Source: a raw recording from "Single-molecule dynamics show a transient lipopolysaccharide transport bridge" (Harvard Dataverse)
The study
The authors film single dye-labelled subunits (LptA, B, C, D or E) of the machine that carries lipopolysaccharide from the inner to the outer membrane of bacteria, inferred to be live Escherichia coli. Some strains carry arabinose-inducible extra proteins; other recordings use LpxC inhibition, each with controls.

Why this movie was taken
It is one of many recordings collected for single-molecule tracking, here an uninduced control (no arabinose) in cells carrying inducible extra wild-type LptC. Yellow to white is labelled LptC, the inner-membrane-anchored subunit (tag and dye unknown). Blue is cell bodies from one inverted phase-contrast still taken about 34 s earlier and repeated, so it cannot show change and may be offset. TIRF lights only the coverslip side of cells. No stimulus. 150 frames, 0.10 s apart, 0 to 15.2 s of a 51 s recording; 30.7 µm spot-rich crop, 0.080 µm per pixel. Smoothed, static background subtracted, fixed contrast, no bleach or drift correction. Spots can vanish by bleaching, blinking or leaving the lit zone; some may be dye on glass. Brightness and counts are not comparable between movies.

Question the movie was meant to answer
How do single labelled LptC molecules behave over time in cells without induction of extra LptC?

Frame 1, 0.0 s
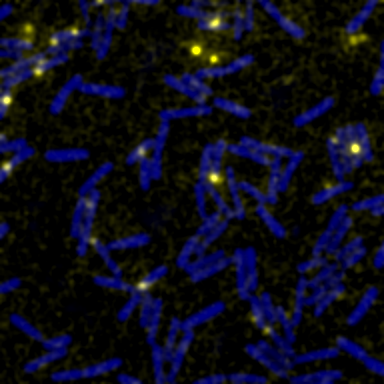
These rod-shaped bacteria, probably live E. coli, build lipopolysaccharide at the inner membrane and must move it across the periplasm to the outer leaflet of the outer membrane. From other work, LptB ATPases power LptF and LptG to extract lipopolysaccharide and push it onto LptC, whose single transmembrane helix anchors it in the inner membrane. From there lipopolysaccharide passes along LptA to LptD/E in the outer membrane. A complete bridge ties LptC to slow outer-membrane proteins, whereas LptC outside a bridge should diffuse faster in the inner membrane. Following single LptC molecules can therefore probe whether they are held or free; here the cells carry inducible extra LptC but received no arabinose, giving the baseline.

At the start, detectable labelled LptC is sparse: most cells show no distinct spot, while a few, including cells within clusters, carry one compact spot on the lit side. Dark cells need not lack LptC, since most copies may be undyed, bleached or out of reach. Two of the strongest spots lie in a gap between cells, so they may be dye on glass, or cells displaced since the earlier phase image. One frame cannot separate bridge-bound from mobile LptC; persistence and displacement will have to.

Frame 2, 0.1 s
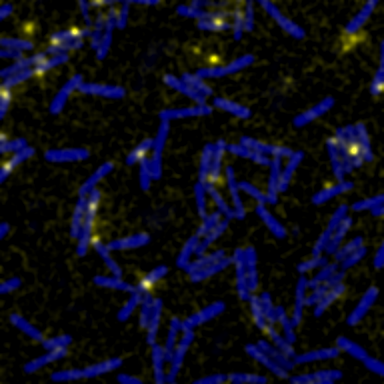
Within one 0.1 s step, several labelled LptC molecules stay detectable and close to their previous positions. In the compact cell cluster at the right, the bright spot shifts by only about 0.2 µm, while the one where several rods meet in the lower left shifts by roughly 0.35 µm. Small membrane-anchored proteins diffuse in the E. coli inner membrane at about 0.13 to 0.4 µm²/s (PMC4276291); even a cautious 0.1 µm²/s would typically carry free LptC about 0.2 µm in this time, so these steps could suit mobile LptC. Localization error, or one molecule dimming as a neighbour lights up, could also produce them, so one step cannot assign bound or free states.

Other signals change abruptly. One of the two gap spots nearly vanishes, as does most of the signal in the central cluster, which leaves two faint signals about 0.5 µm apart; bleaching, blinking or leaving the lit zone probably explains this, and it is not evidence of bridge disassembly. A spot appears at a cell end near the right edge, probably LptC entering the lit zone or its dye recovering.

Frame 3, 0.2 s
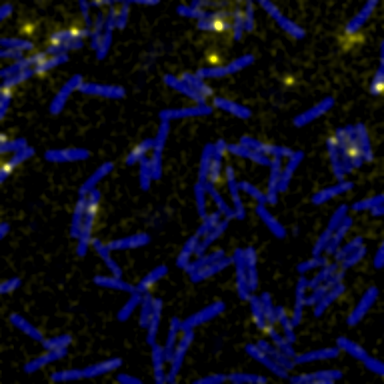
Labelled LptC now shows a range of mobility, although two steps cannot yet sort molecules into states. At the cell end near the right edge, the spot brightens but stays within about 0.05 µm, and the pair in the upper-left cell group also barely moves. Free diffusion at the rate given earlier would usually carry LptC farther, so these are candidates for molecules held in a bridge, though a small step can also occur by chance. In the compact cluster, the bright spot dims and shifts another 0.2 µm or so; the spot in the top cluster brightens and moves about 0.3 µm. Both could be mobile LptC.

The signal where rods meet in the lower left nearly disappears, ending that track, most likely through bleaching, blinking or exit from the lit zone. A spot brightens in open space between cells, while the strong gap spot stays fixed; both are probably dye on glass, showing that immobility alone does not prove bridge binding.

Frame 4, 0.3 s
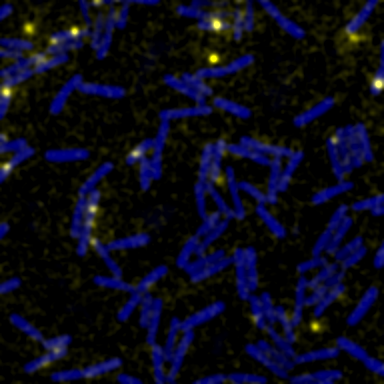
Labelled LptC at the cell end near the right edge now moves about 0.25 µm along the cell after barely moving in the previous step, which weakens my earlier suggestion that it might be held in a bridge. Diffusion includes short steps by chance, so this could be one mobile molecule throughout; release from a bridge is possible but not needed to explain it. LptC in the small central-left cell group also brightens and shifts about 0.2 µm. By contrast, the brighter upper-left signal and one at the left edge stay within roughly 0.05 µm, so they remain candidates for held LptC.

The bright spot in the compact cluster vanishes in one step while its fainter neighbour persists, probably through bleaching, blinking or exit from the lit zone. The spot in open space also disappears and another appears between cells near the lower right. Such off-cell changes, probably dye, show that abrupt loss need not reflect LptC leaving a bridge.

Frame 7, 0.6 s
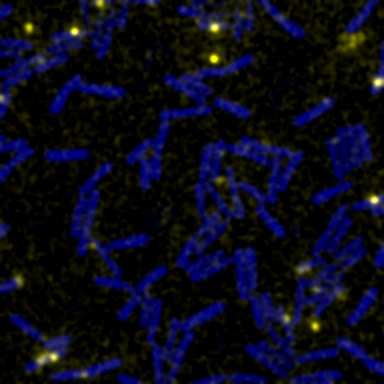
Labelled LptC now separates somewhat better by mobility. In the small central-left group, LptC travels about 0.5 µm along the cell in two steps, roughly 0.35 and then 0.15 µm, before vanishing. This suits mobile LptC diffusing in the inner membrane. One left-edge signal also makes steps of about 0.2 to 0.3 µm while dimming; the other barely moves for one step and then disappears, so left-edge LptC no longer gives firm evidence of holding. By contrast, the bright upper-left signal stays within about 0.05 µm throughout and is now a stronger candidate for bridge-held LptC, although the equally fixed gap spot, probably dye on glass, shows that immobility is not proof. LptC at the cell end near the right edge stays close to that end, so slow diffusion or confinement by the pole could explain it.

The elongated left group loses its signals by 0.5 s, while new ones appear at the right edge and other cells. Bleaching, blinking or passage through the lit zone probably drives this turnover, not bridge turnover.

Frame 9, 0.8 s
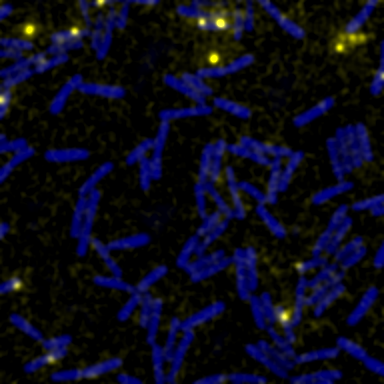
Labelled LptC again shows both large and small steps. In the top cluster, one LptC signal shifts about 0.4 µm and then 0.2 µm, while a neighbour that appears at 0.7 s barely moves in its only step. Near the right edge, the signal at the cell end moves roughly 0.45 µm along the cell, away from that end. This weakens my earlier idea of slow diffusion or polar confinement and suits mobile inner-membrane LptC, although replacement by another molecule is possible. LptC at the lower-left cell tip moves about 0.4 µm and then almost stops, showing again that one short step does not mean capture.

The upper-left signal stays within about 0.05 µm, so it remains the best candidate for bridge-held LptC.

A second bright right-edge signal shifts little and then disappears in one step, probably by bleaching, blinking or leaving the lit zone. Several compact signals emerge from a diffuse off-cell patch, perhaps dye or displaced cell material, and cannot be assigned to LptC in a membrane.

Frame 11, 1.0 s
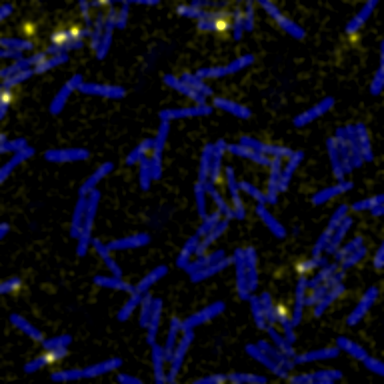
Labelled LptC again divides into nearly stationary and moving signals. The upper-left candidate for bridge-held LptC stays within about 0.05 µm for two more steps, strengthening that case. Signals in the lower-left cell group and at a cell pole in the right-hand group also move only about 0.1 µm or less per step, but these records are short. At the left edge, LptC makes two steps of roughly 0.2 µm, as expected for a mobile inner-membrane protein. The bright top-cluster signal moves less than 0.2 µm in total.

The lower-right signal between cells elongates at 0.9 s, then lies about 0.5 µm from its start. I had called it probable dye; it could instead be mobile LptC in a cell displaced since the phase image, or two emitters switching.

Beside the upper-left candidate, another signal brightens, so their identities could become confused. A strong off-cell spot below the top cluster dims and vanishes without moving, probably by bleaching or blinking.

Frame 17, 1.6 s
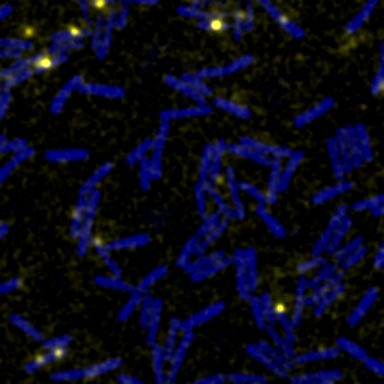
Labelled LptC keeps both nearly fixed and mobile signals. Of the adjacent upper-left signals, one shifts slightly and vanishes by 1.4 s; the other stays within about 0.1 µm and remains a candidate for bridge-held LptC. In the cells below them, another LptC signal brightens over three frames while shifting 0.15 to 0.2 µm per step, as expected for a mobile inner-membrane protein.

The left-edge signal appears to jump about 0.9 µm, but both positions are lit at 1.3 s, so one LptC probably fades as another appears. The lower-left signal brightens, then gives way to two about 1.6 µm apart. That weakens the earlier hint of holding there: molecules may have overlapped and diffused apart, or been replaced, without any complex splitting.

The lower-right signal between cells nearly disappears around 1.2 s, then returns within about 0.1 µm. Blinking of a fixed emitter fits this better than free diffusion, so it is again more likely dye on glass or held LptC.

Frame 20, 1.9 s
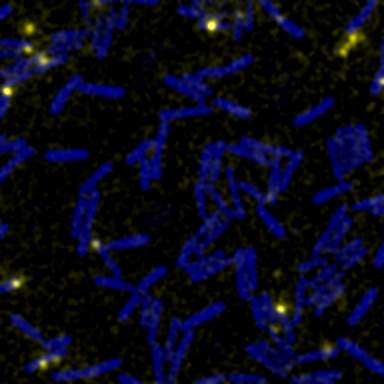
The bright upper-left LptC, until now the best candidate for bridge holding, stays within about 0.05 µm through 1.6 s and is gone at 1.7 s. Loss within one frame and without a shift suggests bleaching, blinking or exit from the lit zone, not release, so the holding case is neither strengthened nor lost; the off-cell gap spot seen earlier was equally still. In the cells just below, a different bright LptC dims from 1.8 s while creeping about 0.25 µm, as slow diffusion or the fading of one of two overlapping molecules would do. The bright top-cluster LptC also does not stay put; it creeps about 0.4 µm in one direction, with steps under 0.2 µm. Slow diffusion fits, though three steps cannot establish a state or directed motion.

LptC at the left-edge cell tip brightens, then moves only 0.1 to 0.15 µm per step. The two lower-left signals close from about 1.6 to 1.2 µm in one step and then change little before one fades, which again mixes long and short steps.

The lower-right gap signal stays within about 0.2 µm, still compatible with dye on glass. Other signals appear or vanish within a frame or two, probably through dye switching or bleaching.

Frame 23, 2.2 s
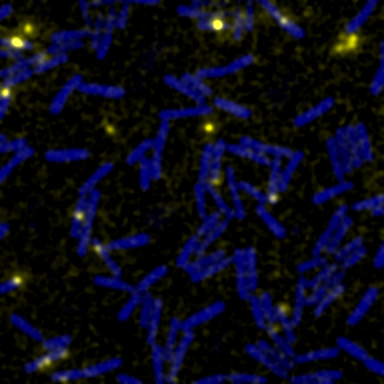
LptC in the top cluster keeps exploring the inner membrane but turns back: it moves about 0.5 µm in the opposite direction to its earlier creep, with steps shrinking from about 0.3 to under 0.1 µm, and ends within about 0.1 µm of where it lay at 1.6 s. An out-and-back path of 0.4 to 0.5 µm suits diffusion within a small stretch of membrane; firm bridge holding throughout is unlikely, and nothing here suggests active transport.

In the elongated left pair, LptC appears and moves about 0.3 µm per step, also as expected for mobile protein. LptC at the nearby cell junction moves about 0.5 µm, then stays within roughly 0.1 µm. Capture is possible, but two short steps cannot show it. At the right-centre cell tip, LptC brightens while staying within 0.3 µm, perhaps slowed or confined by the pole.

In the upper left, an apparent 0.8 µm jump with strong brightening is more likely replacement by another molecule. The lower-right gap signal nearly vanishes, then returns faintly nearby, again suggesting blinking.

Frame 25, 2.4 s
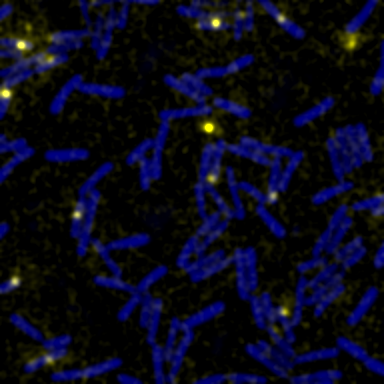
Several labelled LptC molecules take short steps over this interval, but that does not yet show that they are held in bridges. The top-cluster signal, which had ranged about 0.5 µm out and back, now moves only about 0.2 µm in two steps. In the elongated left pair, LptC slows from about 0.3 µm to about 0.1 µm per step, and the right-centre tip signal shifts less than 0.2 µm overall. Capture by a bridge could slow them, but chance short steps of a diffusing protein remain possible. The left-edge LptC stays within about 0.1 µm and is now a better candidate for holding. The fixed off-cell spot varies even less while brightening.

Mobile behaviour persists elsewhere: LptC at the lower-left cell tip steps about 0.3 µm out and partly back. In the central cells, a signal shifts about 0.4 µm, then 0.1 µm, but a faint emitter at the edge of these cells, lit through most of the first 1.8 s about 0.5 µm away, may have pulled its first position aside.

The bright upper-left signal becomes rounder while shifting about 0.4 µm and dims, probably because one of two overlapping emitters is lost. The junction signal fades, leaving its possible capture untested.

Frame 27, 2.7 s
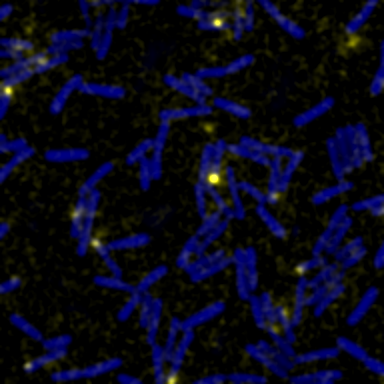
LptC in the central cells and the top cluster now looks confined for a few steps. The central signal brightens strongly yet moves only about 0.1 µm per step or less, and the top-cluster signal stays within about 0.15 µm, prolonging its earlier slowdown. Both could be LptC captured in a bridge, but a few short steps after larger moves remain compatible with slow diffusion. The brightening probably reflects dye switching, a second emitter or closer approach to the coverslip, not bridge formation.

At the left edge, LptC shifts about 0.3 µm in total while dimming, which weakens my earlier case for holding there. In the upper-left group, one LptC makes two steps of roughly 0.45 and 0.2 µm along the cells, as expected for a mobile molecule, although replacement could mimic the longer one; its brighter neighbour fades. At the lower-left cell, loss of one signal and appearance of another about 1.7 µm away probably means replacement.

The off-cell spot dims progressively without moving, probably several dyes bleaching or blinking on glass.

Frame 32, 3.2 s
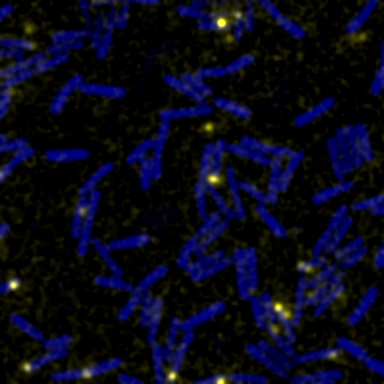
Some LptC now stays put long enough to support holding. The central signal remains within about 0.1 µm for five more steps, whereas free diffusion would usually carry a molecule about 0.4 to 0.5 µm in that time. Its drop in brightness at 2.9 s, without a shift, probably reflects loss of one of two overlapping dyes. At the lower-left cell tip, LptC also stays within roughly 0.15 µm. Bridge binding could hold both, although polar confinement could restrict the tip molecule.

Elsewhere, LptC at the right-centre tip brightens, then its signal spreads and shifts about 0.4 µm into the cell, weakening the case for polar confinement there. The top-cluster signal nearly vanishes at 2.9 and 3.0 s, then returns about 0.25 µm away, suggesting blinking or replacement.

The lower-right gap signal creeps about 0.4 µm after 2.8 s, and a second appears near its former position. My single fixed-emitter reading therefore looks too simple: at least two emitters lie there, one possibly mobile LptC.

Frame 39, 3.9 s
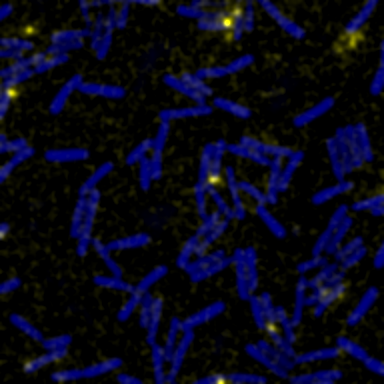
LptC in the central cells gives this recording's best evidence so far for holding. It stays within about 0.1 µm for seven more steps, though free diffusion would typically carry it about 0.5 µm. Bridge binding probably explains this, but stationary dye is not excluded. Lower-left tip LptC also barely moves as it dims, and a signal at the upper-left cell tip brightens and holds position for about four steps.

In the compact right-hand cells, another LptC appears and steps about 0.2 µm twice before vanishing, as mobile protein would. The top-cluster signal dims, then brightens roughly 0.6 µm away; replacement is as likely as motion.

The gap between lower-right cells holds at least three emitters that switch largely in place, so the earlier creep may have been one fading as another brightened; the third later shifts about 0.3 µm. Several signals disappear together after 3.5 s, while central LptC persists, which fits dye loss or exit from the lit zone and does not show bridge disassembly.

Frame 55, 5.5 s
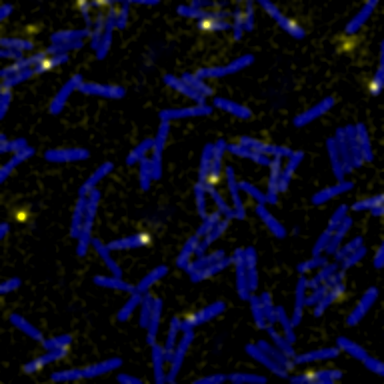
LptC in the central cells stays held, with its centre returning to within about 0.15 µm over another 1.6 s, whereas free diffusion would typically carry it about 0.8 µm. Together with the earlier record this makes about 3 s in one place, so bridge binding remains the likely explanation; stationary dye is still possible. Its signal spreads around 5.0 to 5.3 s toward the faint emitter seen earlier about 0.5 µm away at the cells' edge, so a second emitter lighting up explains the spread better than movement.

At the upper-left cell tip, LptC flickers near its earlier place until about 4.6 s, then wanders over roughly 0.5 to 0.7 µm along the cell before fading by 5.5 s. That weakens its case for holding, although release or replacement cannot be told apart.

In the top cluster, one LptC fades and another appears about 2 µm away, too far for likely diffusion, then settles after a step of about 0.4 µm. LptC at a central-left cell end brightens nearly in place by 5.5 s, so holding or polar confinement may apply. A bright off-cell spot at the left is probably dye.

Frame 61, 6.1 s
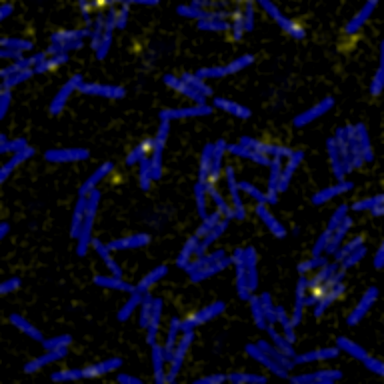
LptC in the central cells stays within about 0.15 µm for another 0.6 s, extending its stay to more than 3 s, so bridge binding remains the likely reading. It has dimmed by 6.1 s without shifting, which suggests dye loss rather than release. LptC at the end of a lower-centre cell also keeps its place throughout and becomes a weaker candidate for holding.

In the upper-left cells, LptC moves about 0.3 µm, then dims and stays within roughly 0.1 µm. Capture after diffusion could do this, but so could loss of one of two overlapping molecules. A new LptC signal in the small central-left group brightens from 5.7 s, drifts up to 0.25 µm and then settles. An off-cell spot nearby appears at the same time and is equally still, so arrival and immobility alone do not show bridge entry.

Central-left cell-end LptC nearly vanishes in one step, leaving my holding or confinement idea there untested. In the compact right-hand cells, signals flicker and shift 0.2 to 0.3 µm, probably several LptC molecules that cannot be tracked separately.

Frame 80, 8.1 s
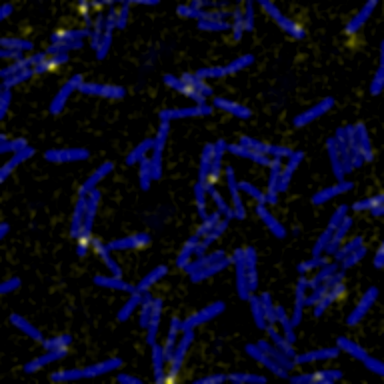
LptC in the central cells remains held: its signal stays within about 0.2 µm through 8.1 s, extending its stay beyond 5 s, when free diffusion would typically carry it more than 1 µm. It regains brightness from 6.4 s, so the dimming I attributed to dye loss was probably fluctuation. Bridge binding still fits best, though stationary dye cannot be excluded.

Other LptC is less confined. In a cell beside the top cluster, LptC travels about 1 µm along the cell between 6.7 and 8.0 s in steps of about 0.1 to 0.25 µm, as a free inner-membrane protein would. In the small central-left group, LptC shifts roughly 0.3 to 0.4 µm in each of two sampled intervals, then pauses and vanishes by 7.4 s; its earlier settling was therefore not lasting capture. The lower-centre cell-end signal drops out near 7.0 s, and a brighter one lies about 0.65 µm along the cell at 7.3 s, then is lost; replacement or movement weakens that holding candidate.

In the upper-centre cluster, faint LptC detected from 7.1 s shifts about 0.3 µm, then stays within 0.1 to 0.15 µm, perhaps newly captured. A pair in a lower-left cell appears by 6.7 s and fades, probably through dye switching or bleaching.

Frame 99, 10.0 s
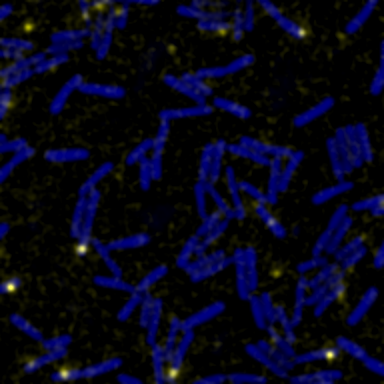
Labelled LptC in the central cells, the best held candidate, keeps its place until 8.7 s and is undetectable from 8.8 s, after about 6 s in one spot. It fades within two frames without shifting, so bleaching or exit from the lit zone is likelier than release from a bridge. Another signal lights about 1.3 µm along the same cell while the held one is still faintly visible; it is too far for release in 0.1 s and is probably a different molecule.

Elsewhere LptC is mobile, and detectable signals rise to about twenty per frame near 9.3 to 9.7 s as several dyes switch on. In the upper-left cells LptC shifts roughly 0.1 to 0.6 µm per sampled interval, around the 0.35 µm expected for free diffusion over 0.3 s. At the left edge, LptC moves about 0.6 µm along a cell between 9.4 and 9.7 s, then partly back as it dims.

New candidates for holding appear by 9.4 s: LptC in a lower-left edge cell and in a lower-right cell, each staying within about 0.1 to 0.15 µm for 0.6 s. Their record is still short. At the lower end of the elongated left group, LptC persists for about 2 s but wanders over more than 1 µm near the cell end, so it is mobile and perhaps limited by the pole, not held.

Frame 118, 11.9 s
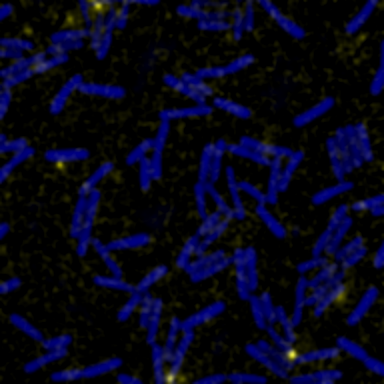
Far fewer LptC molecules are now detectable: signals fall from about sixteen per frame at 10.0 s to about six by 10.2 s and stay near that level. Bleaching, blinking or exit from the lit zone probably explains this, and it does not report bridge loss. LptC in the lower-right cell stays within about 0.15 µm to 11.3 s, extending its stay to nearly 2 s, when free diffusion would typically carry it about 0.9 µm. Bridge binding is a good explanation, though fixed dye remains possible. Its fading signal then lies about 0.4 µm nearer the cell end at 11.7 to 11.8 s and is lost by 11.9 s, so release or replacement may have preceded dye loss. A bright signal beyond that cell's other end at 11.9 s is about 3 µm away, so it must be another emitter.

My other recent candidate for holding, in the left-edge cell, weakens: its signal shifts about 0.4 µm by 10.3 s, lingers, then shifts again by 11.6 s. Confined diffusion or replacement could explain this.

In the lower-right crowd, LptC moves about 0.2 µm, then 0.6 µm, by 11.0 s, as mobile protein would. At the upper junction of the elongated left group, LptC lingers within about 0.4 µm from 10.6 s, perhaps slowed or confined by the pole.

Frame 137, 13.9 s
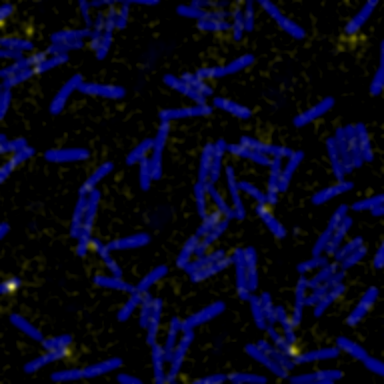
Labelled LptC again shows both restraint and mobility. In the left-edge cell of the lower half, LptC detected from 12.2 s stays within about 0.25 µm through 13.9 s, when free diffusion would typically carry it about 0.8 µm. Bridge binding could hold it, but polar confinement or fixed dye remains possible; its changes in brightness do not report bridge state.

LptC in the V-shaped pair at the bottom travels about 1.5 µm into the cell between 11.9 and 12.9 s, hovering at first and covering about 0.9 µm of this after 12.4 s. It then barely moves by 13.3 s and is lost by 13.6 s. This suits diffusion in the inner membrane and needs no directed transport; a faint emitter just off the pair stays fixed meanwhile, so the field itself did not shift.

In the lower-right cell, LptC reappears near its earlier held position at 12.2 and 12.8 s, then moves about 0.7 µm along the cell by 13.3 s in a run of steps up to about 0.3 µm. That run fits a mobile molecule, whether released there or newly arrived, so its return does not prove that held LptC had blinked. The neighbouring gap signal also vanishes and returns nearby, suggesting dye switching.

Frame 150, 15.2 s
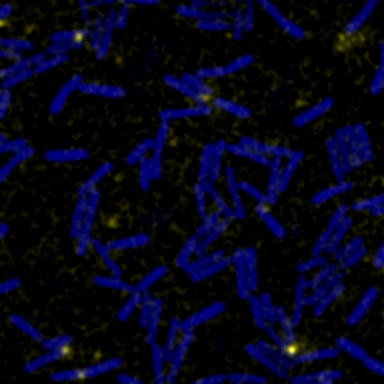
Labelled LptC ends the movie with the same mix of behaviours, some molecules restrained and others mobile or briefly detected, but far fewer can be seen: about eight per frame against more than twenty in the first second, most likely through dye bleaching. In the left-edge cell, LptC shifts back and forth by up to about 0.5 µm near the cell end until 15.0 s, so my bridge-holding case there weakens in favour of polar confinement. It is bright then and gone by 15.2 s, probably through bleaching, blinking or leaving the lit zone.

At a lower-left cell end, LptC stays within about 0.25 µm for 1.3 s, against roughly 0.7 µm expected for free diffusion; bridge binding is possible, but so are confinement and fixed dye. LptC at the central-right cell tip fades and returns in place, suggesting blinking. The lower-right gap emitter also stays put after 14.5 s, while a neighbour moves about 0.3 µm and disappears.

Without induction, LptC thus appears heterogeneous: central LptC best supports holding, but these short tracks cannot give the bound fraction.

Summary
E. coli (inferred) builds lipopolysaccharide at its inner membrane. From other work, the LptB₂FG ATPase extracts it and passes it to membrane-anchored LptC, then through LptA to LptD/E in the outer membrane. A complete bridge should restrain LptC, while unbridged LptC should diffuse in the inner membrane.

Labelled LptC stayed sparse and turned over quickly, mostly through dye switching, bleaching or movement out of the lit zone; detectable signals fell from about 22 to about 8 per frame. Some molecules moved: about 1 µm along a cell beside the top cluster from 6.7 to 8.0 s, and about 1.5 µm in a V-shaped pair between 11.9 and 12.9 s. Others stayed put: the central-cell signal kept within roughly 0.2 µm from about 2.4 to 8.7 s, then vanished without shifting; an upper-left signal kept within 0.05 µm until 1.6 s and was gone in the next frame; and a lower-right signal held for nearly 2 s until 11.3 s. Several other early candidates later shifted. No sustained change in mobility appeared over 15.2 s.

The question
This movie answers the question partly. Without induction, labelled LptC looks heterogeneous: some molecules move as expected for a free inner-membrane protein, while others stay nearly fixed for seconds, as bridge binding would predict. Across about 100 in-cell tracks of at least five frames, the typical step was about 0.17 µm per 0.1 s, and about one track in ten spread less than 0.06 µm. A second uninduced recording gave similar values; so did one induced recording, but single fields cannot test an effect of extra LptC. The central signal (2.4 to 8.7 s) is the longest evidence for holding; the upper cell (6.7 to 8.0 s) and the V-shaped pair (11.9 to 12.9 s) best show mobility. Fixed off-cell emitters, such as those at 0.0 and 2.4 s, look equally still or stiller, so immobility does not prove binding. Sparse, short tracks give no reliable bound fraction or lifetime and capture no certain binding or release.

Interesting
1. The central site holds at least two emitters about 0.5 µm apart. One is lit at 0.0 s, dark from about 0.3 to 2.1 s, then held from 2.4 to 8.7 s; the other, at the cells' edge, is lit through most of the first 1.8 s and again around 2.6 to 4.2 and 5.0 to 5.5 s. One held LptC may have blinked, or the place may gather several bridges or stuck dyes. Confidence is low. Mapping all localizations, with dye-only and untagged controls, would test this.

2. Several restrained signals lie at cell ends, such as the lower-left end at 15.2 s. Poles may confine LptC or retain bridges, but membrane curvature shortens projected steps and crossing cells hide boundaries. TonB, which also sits in the inner membrane and reaches across the periplasm, keeps within about 0.27 µm of its centre (PMC5147803), so short-range restraint need not mean an Lpt bridge. Confidence is low to moderate. Tracking LptC and a free single-helix protein, with positions normalized to simultaneous cell outlines, would separate these.

3. A diffuse patch with compact signals recurs just beyond a top-right cell through the movie, strong at the start and end but nearly gone around 10.0 s. Its recurrence is clear; its identity is not. It could be a displaced cell, shed or lysed membrane carrying LptC, or dye aggregate. Simultaneous phase imaging with a membrane dye and a lysis marker would tell.

